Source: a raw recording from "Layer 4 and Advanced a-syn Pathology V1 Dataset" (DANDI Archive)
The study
The authors injected alpha-synuclein preformed fibrils, which seed Lewy-like aggregates, into mouse primary visual cortex (V1) and imaged neuronal calcium there in living mice, in layer 4 at 3-6 months after injection and in another mouse line at a later stage.

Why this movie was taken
It is one of many runs collected to follow V1 activity, not chosen for what it shows. Live Scnn1a-Cre:GCaMP8s mouse 1844, 6 months after injection; the file does not say whether it received fibrils or was a control. The run is labelled DG, read as drifting gratings; stimulus times are not stored. Two-photon imaging of GCaMP8s, targeted mainly to layer 4 excitatory neurons, brighter when they fire; it does not label aggregates. Left: fluorescence, fixed contrast. Right: same field, dF/F against each pixel's 30th percentile in this clip, black 0% to white +59%; fine speckle is noise, embossed edges are tissue motion. 150 frames, 0-59.6 s, about 0.4 s apart, each averaging 4 raw frames (10 Hz); excerpt of raw frames 181-780 of 1500. Frames rigidly aligned (largest shift 3 px) and smoothed; bleaching not corrected. Scale not recorded; the picture may be rotated or mirrored.

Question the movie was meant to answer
During a visual stimulation run, which cells, if any, change in fluorescence, when, and are changes isolated or shared across the field?

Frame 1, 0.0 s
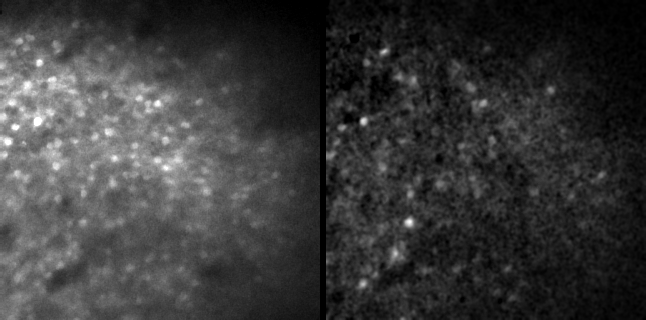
Layer 4 excitatory neurons of primary visual cortex are being filmed through the calcium that enters when they fire. In mouse V1 generally, these cells receive thalamic visual input, amplify it through recurrent connections under local inhibition, and pass it on to layer 2/3; many respond best to particular grating orientations and directions. Spikes open voltage-gated calcium channels, and GCaMP8s binds the calcium and brightens, dimming over hundreds of milliseconds as the cell clears it. The run asks which cells drifting gratings recruit, and whether they act singly or together. Seeded alpha-synuclein could alter that recruitment, but this mouse's treatment is unknown.

At the opening the population is mostly near its own baseline, with sparse activity. Many compact somata are visible in the raw fluorescence within hazy neuropil, yet only a few scattered cells are strongly raised in dF/F, among them two well-separated somata in the close-up, while several others are weakly raised. Their neighbours stay near baseline, so this is not a field-wide event. A soma bright only in raw fluorescence may simply express more sensor. Dark elongated gaps are probably blood vessels; the dim corner probably reflects weaker expression or optical access. One frame cannot separate visually driven from spontaneous firing.

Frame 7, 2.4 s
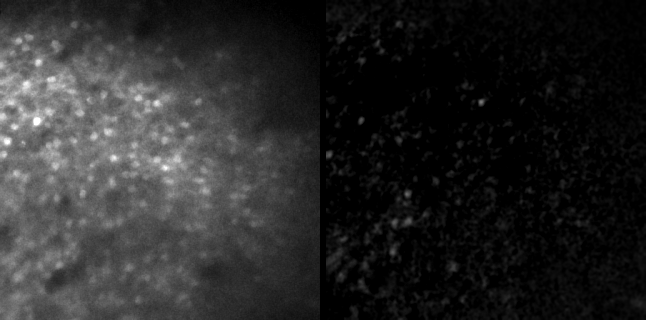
Individual layer 4 neurons take turns being active here, with no sign of the population firing together. The soma that was strongest in the close-up fades over about 1.2 s, as expected when firing slows or stops and the cell clears its calcium. A neuron just above it, only weakly raised at first, brightens at 1.2 s, stays raised through 1.6 s and then declines. Because these neighbours peak at different times, they probably receive partly different input or have different tuning, although spontaneous firing would look the same. The soma toward the upper left of the close-up also weakens early, then stays modestly raised.

At 2.4 s the shared signal falls by about 9% within one frame. In the raw fluorescence the somata stay sharp and in place, so brain movement or loss of focus is an unlikely cause. Neuropil clearing its calcium as a shared input ends is a better fit, although a change in illumination would look similar. A few somata still stand above the darkened background, so their calcium had probably not fully cleared.

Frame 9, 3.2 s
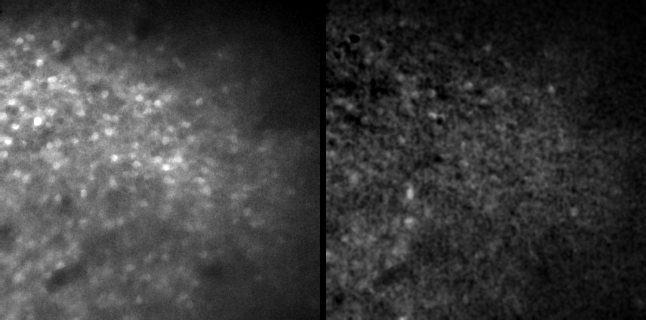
The layer 4 tissue regains its shared fluorescence, while only a few neurons stand out as individually active. The signal returns in steps, slightly at 2.8 s and mostly by 3.2 s, when a weak, diffuse rise covers most of the field. Neuropil, where dendrites and axons of many labelled cells mix, probably supplies much of it, driven by visual input or arousal. Paired bright and dark edges on some somata show slight local displacement, but the somata stay sharp throughout, so a return to focus is not needed to explain the recovery. The frames cannot yet say what paces the input.

Two neighbouring somata in the close-up are more convincing. Both stay visible through the dark state, are faint at 2.8 s, and stand above the surrounding neuropil at 3.2 s, so they probably hold raised calcium or have fired again. The upper one looks elongated, so displacement may contribute. Most other somata do not rise distinctly above the haze.

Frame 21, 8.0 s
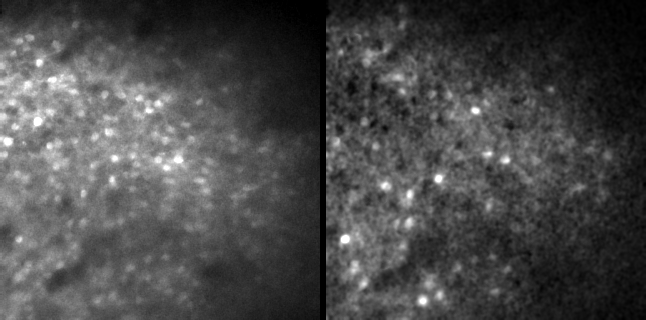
Several separated layer 4 neurons become strongly active almost together at 7.6-8.0 s, the clearest shared recruitment so far, though still sparse. Most of these cells switch on at 7.6 s, and about 20 of the roughly 200 somata that can be followed are raised, across the middle and lower field; neighbours between them stay near baseline. Some, including the cell just right of the established pair, were already weakly raised, so the onset is not strictly simultaneous. Shared input from a grating, selectively exciting suitably tuned cells, is one likely cause; spontaneous network activity or arousal would look similar. Neuropil brightens at the same time, consistent with shared input.

Before this, activity is smaller and more scattered, including a loose group in the lower field at 4.4-4.8 s. The upper cell of the pair peaks at 4.0 s and again at 6.0 s, and both stay raised through 8.0 s. That outlasts the usual decay of GCaMP8s after brief firing, so they probably kept firing. Another soma in the upper left flares only at 6.0-6.4 s, even as the shared signal dims.

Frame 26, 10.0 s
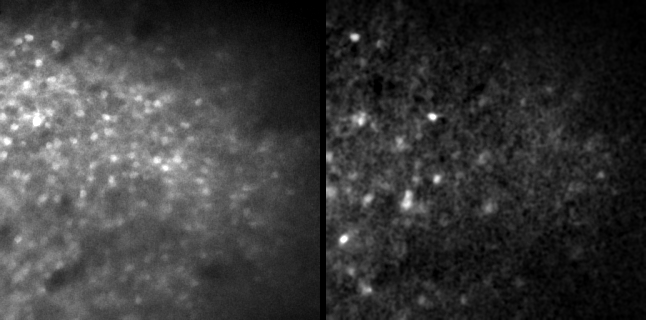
The layer 4 population replaces part of its active group instead of switching off together, so the shared recruitment at 8.0 s breaks up into cell-by-cell time courses. The cell in the upper middle and two to its lower right fade within about 0.8 s, as expected when firing drops and calcium is cleared. The left-edge cell stays strong throughout, probably through continued firing, while the one right of centre declines slowly.

New cells join at different times. One near the top left brightens sharply at 8.4 s and is only slightly weaker by 10.0 s; another below it also rises at 8.4 s. A centre-left soma is faint at 9.2 s and strong at 9.6-10.0 s, as two touching somata below it strengthen.

Differently tuned cells following a changing grating could produce this turnover, as could spontaneous firing. Neuropil falls back over the same period, through less shared input, tissue settling, or both.

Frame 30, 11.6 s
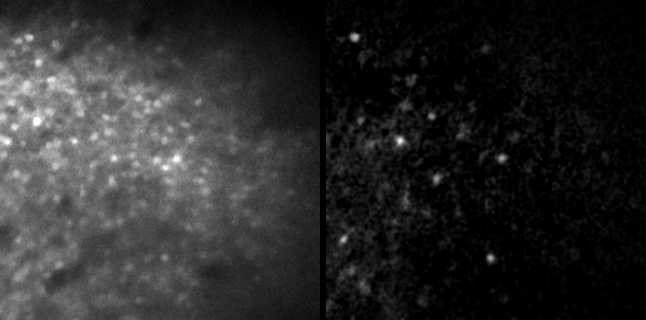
Layer 4 activity stays sparse and keeps changing membership: neurons join singly while others clear their calcium, with no second shared onset. A cell right of centre switches on by 10.8 s, holds at 11.2 s and weakens by 11.6 s. Another, well below it, appears abruptly at 11.2 s and is already dimmer one frame later, which suggests a brief burst. A cell in the upper left half, weakly raised since 10.0 s, is strongest at 11.6 s.

Meanwhile the two touching somata fade from 10.4 s, and the bright cell above them drops between 10.4 and 10.8 s, as expected once firing slows. The top-left cell, the left-edge cell and the one right of the touching pair remain raised, so they probably kept firing. Staggered onsets fit different tuning or spontaneous firing.

The diffuse signal falls in two steps of about 4%, across the field at 11.2 s and mainly in the right half at 11.6 s. Neuropil clearing calcium at different times in different places could do this; the cause is not resolved.

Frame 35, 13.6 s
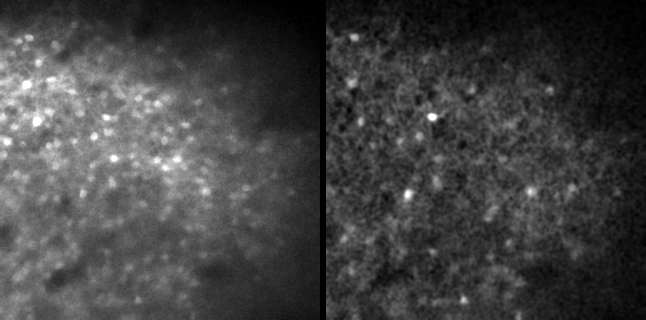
Layer 4 activity passes from a fading group to a new one, and by 13.6 s several neurons rise almost together, the second shared but sparse onset. A centre-left cell that was not distinct at 13.2 s is strong one frame later. A cell to its right, faint at 13.2 s, also strengthens, with weaker rises near the upper left and right. Most labelled neurons do not join. A grating exciting suitably tuned cells is plausible, as is spontaneous network activity or arousal.

One neuron in the upper middle follows its own course: weak at 11.6 s, it switches on by 12.0 s and stays strong, dipping only at 13.2 s, so it probably fired repeatedly. Meanwhile the lower cell that burst at 11.2 s fades over about a second, consistent with calcium clearance, and the left-edge cell finally weakens.

Diffuse fluorescence climbs gradually across the field, most clearly at 13.6 s. Shared neuropil activity may contribute, but the embossed texture at 12.4 s points to tissue motion as well.

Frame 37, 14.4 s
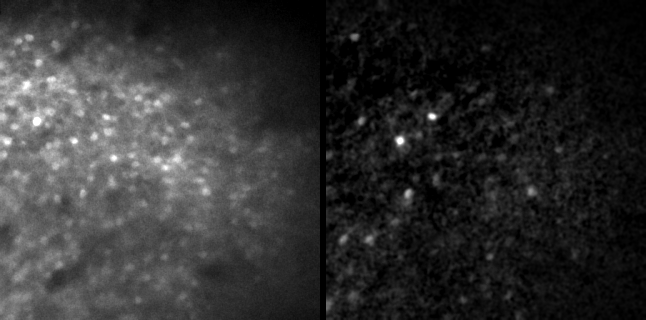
The second shared onset dissolves within a second, as the first did, because layer 4 neurons again follow separate time courses. The centre-left cell that led it dims steadily from 13.6 to 14.4 s, and the cell near the upper left is lost by 14.4 s, as expected when firing drops and calcium is cleared. The upper-middle cell stays strong, so it probably kept firing.

The clearest new recruit is that cell's lower-left neighbour. It is only weakly and diffusely raised at 13.6-14.0 s, then becomes one of the two strongest somata at 14.4 s, probably through a burst. Two somata at the lower left also become more distinct. These opposing changes cannot come from a uniform change in brightness.

Diffuse signal falls in two steps across the field, about 6% at 14.0 s and 3% at 14.4 s. Neuropil clearing calcium after shared input fits this decline, and it may make some somatic dimming look larger than it is.

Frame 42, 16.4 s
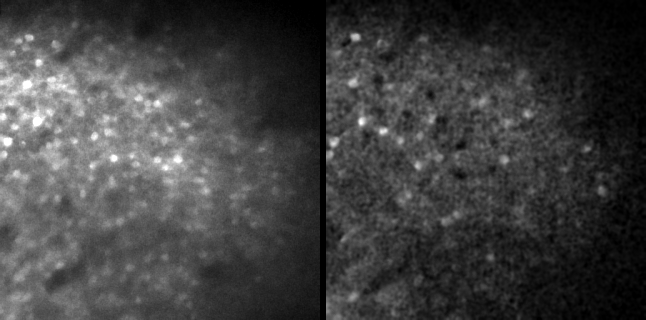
Layer 4 keeps a small active group through a field-wide dimming, then the shared signal returns with a third sparse, shared onset. The upper-middle cell and its lower-left neighbour decline over about two seconds, slowly enough that some firing probably continued. The cell to their left strengthens to a peak at 15.2 s and stays raised through 16.4 s, while a right-hand lower cell flares at 14.8 s and dims one frame later, as after a brief burst. These separate courses again suggest different input to each cell.

The diffuse signal sinks until only the most active somata remain at 15.6 s, then rebounds at 16.0-16.4 s. Somata stay sharp and in place, so neuropil excited by a grating or by arousal is the likelier source than a focal shift. The dark spots within the haze lie mostly between labelled somata, where fluorescence stays near baseline as the surroundings rise. At 16.4 s about ten somata newly stand above their surroundings, clearest in the left half. This resembles the onsets at 8.0 and 13.6 s; a stimulus or spontaneous drive could cause it.

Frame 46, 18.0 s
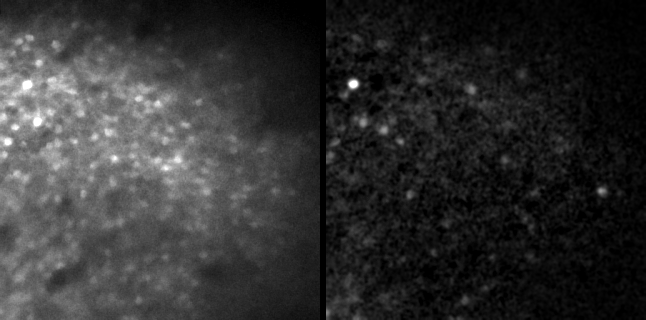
One layer 4 neuron begins strong, sustained firing while the shared diffuse activity dies away. The cell in the upper left, only moderately raised at 16.4 s, jumps at 16.8 s and stays at the top of the dF/F scale through 18.0 s. A single brief burst should already be fading, so it probably kept firing, to a preferred grating or spontaneously. The far-right cell also strengthens at 16.8 s and remains raised, but most neurons do not join.

The two neighbours below the bright cell stay strong through 17.6 s, the right one clearest at 17.2 s, then dim at 18.0 s. Their persistence as the haze falls favours real firing over a passing focus change. The left-edge cells fade too, while two other cells rise weakly from 17.6 s.

The diffuse signal drops at 16.8 s and again at 18.0 s, through neuropil calcium clearance, tissue settling, or both. The dark spot beside the bright cell could be displacement and does not establish inhibition.

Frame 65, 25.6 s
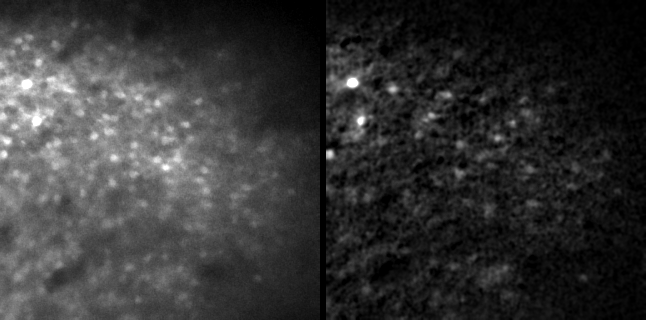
Two layer 4 neurons that were active together around 17 s become active again in sequence, then overlap, a weak hint of a recurring partnership. The sustained upper-left cell weakens by 19.2-20.4 s and is lost in the haze at 21.6 s, as expected when firing drops. It returns to the top of the scale at 23.6 s, while the left of the two cells below it follows only at 24.8-25.2 s; its right neighbour does not return. A lag of over a second argues against one common trigger. Shared tuning to a repeated grating is possible, but so is coincidence.

In between, activity passes through other cells. A scattered group builds from 20.0 to 21.6 s, a centre-left cell peaks at 21.6 s and dims over about four seconds, and a cell above it fires at 23.2-23.6 s. At 22.8 s all raw somata blur, the clearest movement or loss of focus so far; the many cells distinct at 23.2 s may partly reflect focus returning. Diffuse signal peaks at 21.6 s with somata sharp, so neuropil input probably contributes. Embossing at 25.6 s marks tissue motion, so weaker rises there are uncertain.

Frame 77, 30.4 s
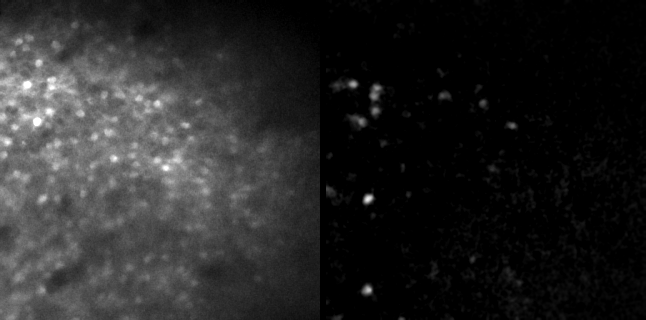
The recurring pair of layer 4 neurons fires on together, then separates as activity passes to neighbouring cells and on to distant ones. Both members stay strong through 27.2 s despite swings in the diffuse signal, so they probably kept firing rather than moving into focus. They weaken by 28.8 s, but only the upper one rebounds at 29.6 s. They may share some input, but they are not locked together. Most of the weaker rises at 25.6 s are gone by 26.4 s, consistent with tissue motion.

The upper cell's right neighbour switches on by 28.0 s, peaks at 28.8 s and fades, while a cell beneath it joins and stays moderately raised. Two well-separated cells lower in the left half then appear between 28.8 and 29.6 s and are still raised at 30.4 s. Their near-simultaneous onset could reflect similar tuning or chance. Diffuse signal almost vanishes at 30.4 s, through quieter neuropil or a focal shift, yet these somata persist, which supports cell-specific firing.

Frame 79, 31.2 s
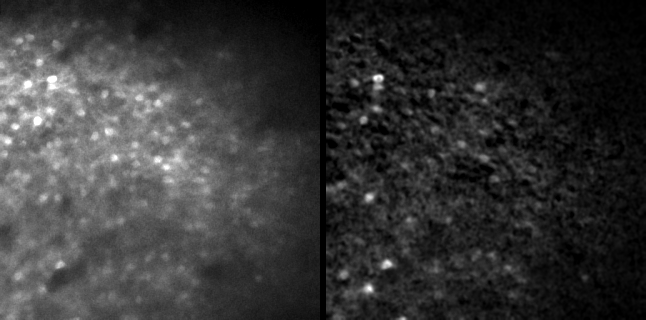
Two well-separated layer 4 neurons switch on together within one frame at 31.2 s, while two already active cells keep their calcium raised. One newcomer lies beside the dark, probably vascular gap in the lower left. It is not distinct at 30.8 s, then stands out in both raw fluorescence and dF/F, so it probably fired a burst. The other, in the upper left, brightens sharply where only moderate signal was present before, with a clear raw increase too. Near-simultaneous onset could reflect shared visual drive or chance.

The two lower cells from the previous interval persist; the upper one weakens gradually while the lower stays strong, which suggests different firing even though they started together.

Diffuse signal begins returning at 30.8 s and covers most of the field at 31.2 s. Neuropil input may contribute, but the embossed texture across the upper left marks tissue motion, so the many weak somatic rises there are not secure recruitment.

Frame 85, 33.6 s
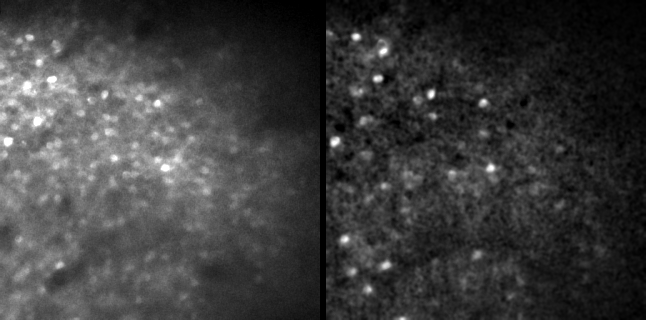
Layer 4 recruits a new sparse group in stages, ending at 33.6 s with three widely separated neurons strong together: one at the left edge, one right of centre and one at the lower left. The first two jump within one frame, while the lower-left cell climbs over about a second, so the group shares a peak more than an onset. A shared drive, such as a grating suiting all three, could explain this, as could coincidence, and most labelled cells do not join.

Before that, a cell near the top left is faint at 32.0 s and jumps to the top of the dF/F scale at 32.4 s, with a raw increase. An upper-middle cell climbs to its peak by 32.8 s. Both stay strong, which suggests repeated firing. The upper-left newcomer of 31.2 s fades by 32.4 s and returns at 33.2 s, probably a second burst. The cell beside the lower-left vessel remains raised throughout.

The embossing has largely cleared by 32.4 s, so these later onsets are more secure. The curved signal beside the top-left cell at 32.4 s may still be displacement, although a compact soma there stays bright from 32.8 s.

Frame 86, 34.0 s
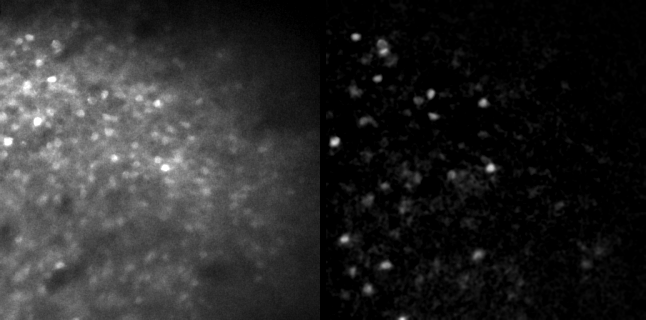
The sparse layer 4 group recruited by 33.6 s outlasts a sudden loss of the shared signal. Diffuse fluorescence falls by about 11% across the field within one frame, while compact somata stay clearly raised. The three neurons strong at 33.6 s (left edge, right of centre and lower left) remain among the strongest, which supports real calcium entry rather than part of a passing field-wide brightening.

The upper-middle cell, the top-left cell and several others dim, but much of that could be the haze they share with the surrounding neuropil, so it does not show that they stopped firing. Two somata, one just below the upper-middle cell and one in the lower centre, dim only as much as their surroundings, so they probably fired on.

Somata stay sharp and in place, so neuropil clearing calcium as shared input ends is likelier than a focal shift; GCaMP8s is fast enough, halving in about 0.2 s in fly visual neurons (PMC10060165). The sharp falls at 2.4, 6.0, 14.0 and 22.0 s lie nearly whole multiples of 4 s before this one, which suggests a paced input such as a repeating grating. Other falls, as at 15.6 s, do not fit.

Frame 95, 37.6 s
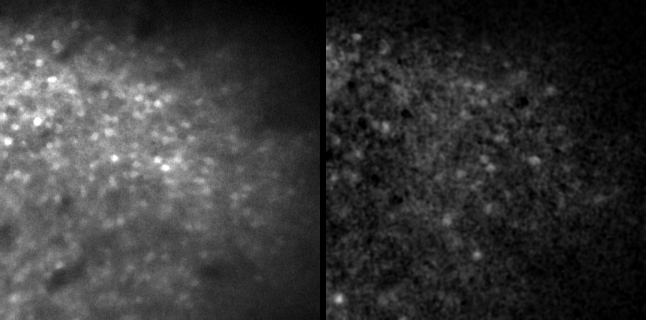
Layer 4 turns over its active group in about two seconds, then individual activity is largely lost in a field-wide rise. Of the three neurons strong at 33.6 s, the left-edge and right-of-centre cells are still clear at 34.4 s but faint by 35.2 s, as expected once firing slows and calcium is cleared. The cell beside the lower-left vessel holds out to 35.2 s before weakening, so it probably fired for longer.

A neuron to the right of the upper-middle cell stays strong through the quiet background and is still raised at 36.8 s. By 36.0 s new cells join it, including one near the left edge and an elongated pair of touching somata near the centre. The lower-centre cell fades and brightens again by 36.8 s, probably a second burst, and the top-left cell flares then too. Changing visual drive or spontaneous firing could explain this staggered exchange.

At 37.6 s diffuse signal covers the field. Somata stay sharp, and the dark spots are mostly tissue between labelled somata that simply does not share the rise, so neuropil input is the likelier source. The far lower-left soma, rising since 36.4 s, stands out above it and probably fired.

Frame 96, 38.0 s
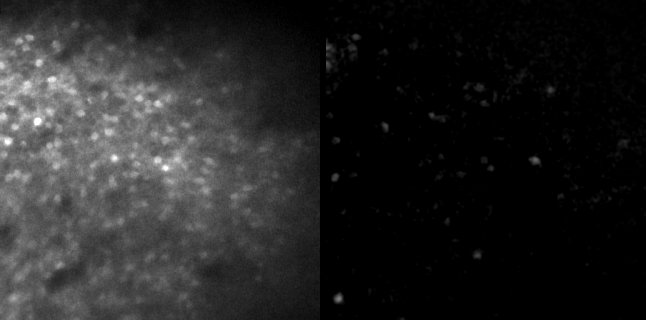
The shared signal in layer 4 falls by about 13% within one frame, leaving a sparse set of neurons with raised calcium, much as at 34.0 s. The far lower-left soma keeps nearly the same lead over its surroundings, which supports the earlier reading that it fired. The lower-centre cell dims but stays distinct, and the right-of-centre soma stays raised while the tissue around it falls to baseline, so it probably kept firing. A left-edge soma also holds up against the fall. In the upper left, an active cell weakens but remains clear.

Other somata, including one in the lower middle, sink with the haze, so their rises at 37.6 s were probably largely shared background rather than individual recruitment.

This loss comes exactly 4 s after the last. Since somata are equally sharp on both sides of it, neuropil clearing calcium after a paced input, such as a repeating grating, explains it better than movement of the tissue. Two adjoining spots near the centre become distinct only now; slight displacement could explain them as well as firing.

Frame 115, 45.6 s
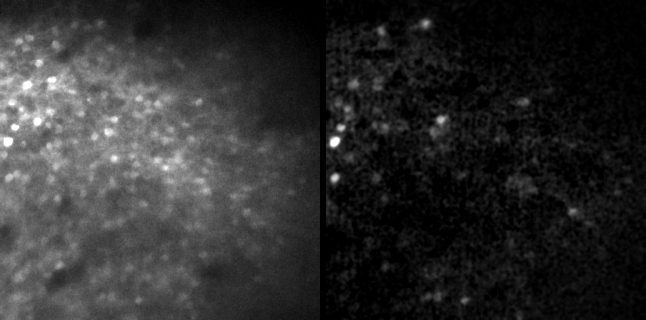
Layer 4 activity narrows to almost one strongly firing neuron, then broadens again into a sparse shared group. The set active at 38.0 s is mostly lost in diffuse signal by 39.2 s. At 40.4 s a soma in the left half, above the vessel, jumps to the top of the dF/F scale and brightens in raw fluorescence. It holds there for over a second, stays distinct as the haze collapses by about 9% at 42.4 s, and is faint by 44.4 s, so its calcium probably outlasted a single burst through further firing. That collapse again falls on the 4 s rhythm of the losses at 34.0 and 38.0 s.

At 44.4 s a left-edge neuron fires strongly, and neighbours along that edge join by 44.8 s. By 45.6 s it weakens as its lower neighbour becomes strongest, and another soma below strengthens again after being raised at 38.0 s. Distant cells near the top, left of centre and at lower right join too. A changed grating recruiting suitably tuned cells fits this scattered onset, as does spontaneous network activity.

Dark spots at 40.4-41.6 s lie mostly between labelled somata, so they show tissue that did not share the haze rather than displacement.

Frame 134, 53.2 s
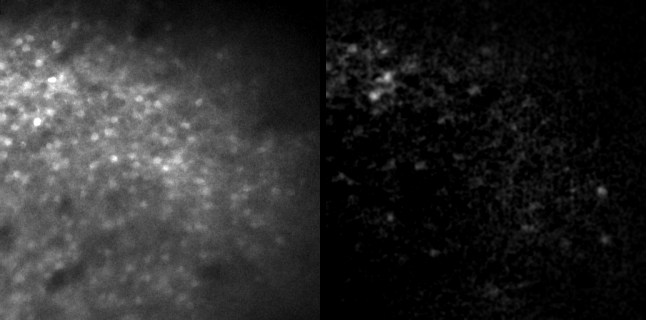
Layer 4 hands activity from the left-edge neurons to a new scattered group, which then narrows to a local cluster before most activity subsides. The left-edge cells are faint at 46.8 s, when all raw somata soften, a clear movement or focus change. They stay weak at 48.0 s when somata are sharp again, so their calcium had probably cleared.

At 47.6 s several separated neurons switch on within one frame, the strongest near the middle with a clear raw increase; by 48.0 s they stand out against dark neuropil. Patchy bright neuropil beside an upper-middle soma may partly be displacement after the movement, but the compact cells persist. The strongest is still bright at 49.6 s and faint by 52.0 s, probably after repeated firing. At 49.6 s an upper-left neuron, probably the one that switched on at 31.2 s, reaches the top of the dF/F scale with weaker neighbours below. It remains there at 50.8 s and weakens by 52.0 s, outlasting a single burst. Shared drive from a grating or local recurrent excitation could explain this clustering, as could chance.

At 53.2 s thin haze returns; the two upper-left spots look shifted, so displacement may contribute. A compact right-hand soma probably fired.

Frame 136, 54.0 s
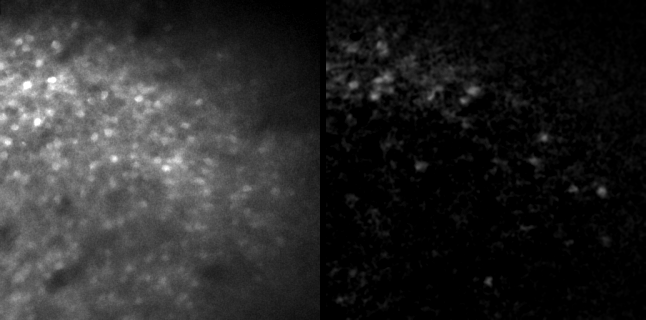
Layer 4 again recruits a sparse, scattered group while the cluster that was strongest in the upper left clears its calcium. The two upper-left somata dim by 54.0 s, gradually, as expected when firing slows. A soma to their left brightens from 53.6 s with a clear raw increase, so it probably fired. In the upper middle, a weakly raised cell strengthens at 53.6 s, and its lower-left neighbour becomes distinct at 54.0 s as the haze falls and its raw signal rises. A centre-left cell flares at 53.6 s and is already dimmer one frame later, which suggests a brief burst. Shared grating drive or spontaneous activity could explain these staggered onsets.

The right-hand soma stays raised throughout, supporting the earlier reading that it fired, and a few weaker cells appear in the right half and lower centre.

The diffuse signal rises and falls by about 7% within 0.8 s, with somata sharp at its peak. Neuropil input is the likelier source, and its loss at 54.0 s matches the 4 s spacing of the falls at 34.0, 38.0 and 42.4 s.

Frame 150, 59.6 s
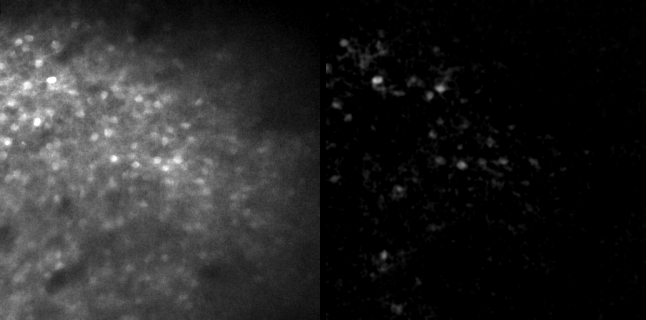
Layer 4 falls almost silent, then rebuilds through two neurons into a last scattered group. The 54.0 s set, including the right-hand soma, has nearly vanished by 54.8 s as calcium clears, leaving one to three distinct cells. An upper-middle cell fires alone at 55.2-55.6 s, in the darkest moment of the clip. At 56.0 s a soma beside the lower-left vessel, next to but separate from the one active near 31 s, becomes strong in dF/F and raw fluorescence. It dips at 56.8 s, is strong again at 57.6 s and fades by 59.6 s, which suggests repeated firing; a neighbour below it flares at 58.0-58.4 s.

The upper-middle cell peaks again at 57.6 s as top-left somata brighten, though embossed haze makes the latter less secure. By 59.6 s an upper-left soma, the upper-middle cell's neighbour and a central cell have strengthened, so they probably fired.

Across the clip, fluorescence sinks by about 15% in all regions, through bleaching or slow drift, which darkens the late frames. Convincing changes are sparse and cell-specific. Sharp shared falls recur at about 4 s spacing, consistent with stimulus pacing; no single response can be assigned to a grating, and nothing to alpha-synuclein.

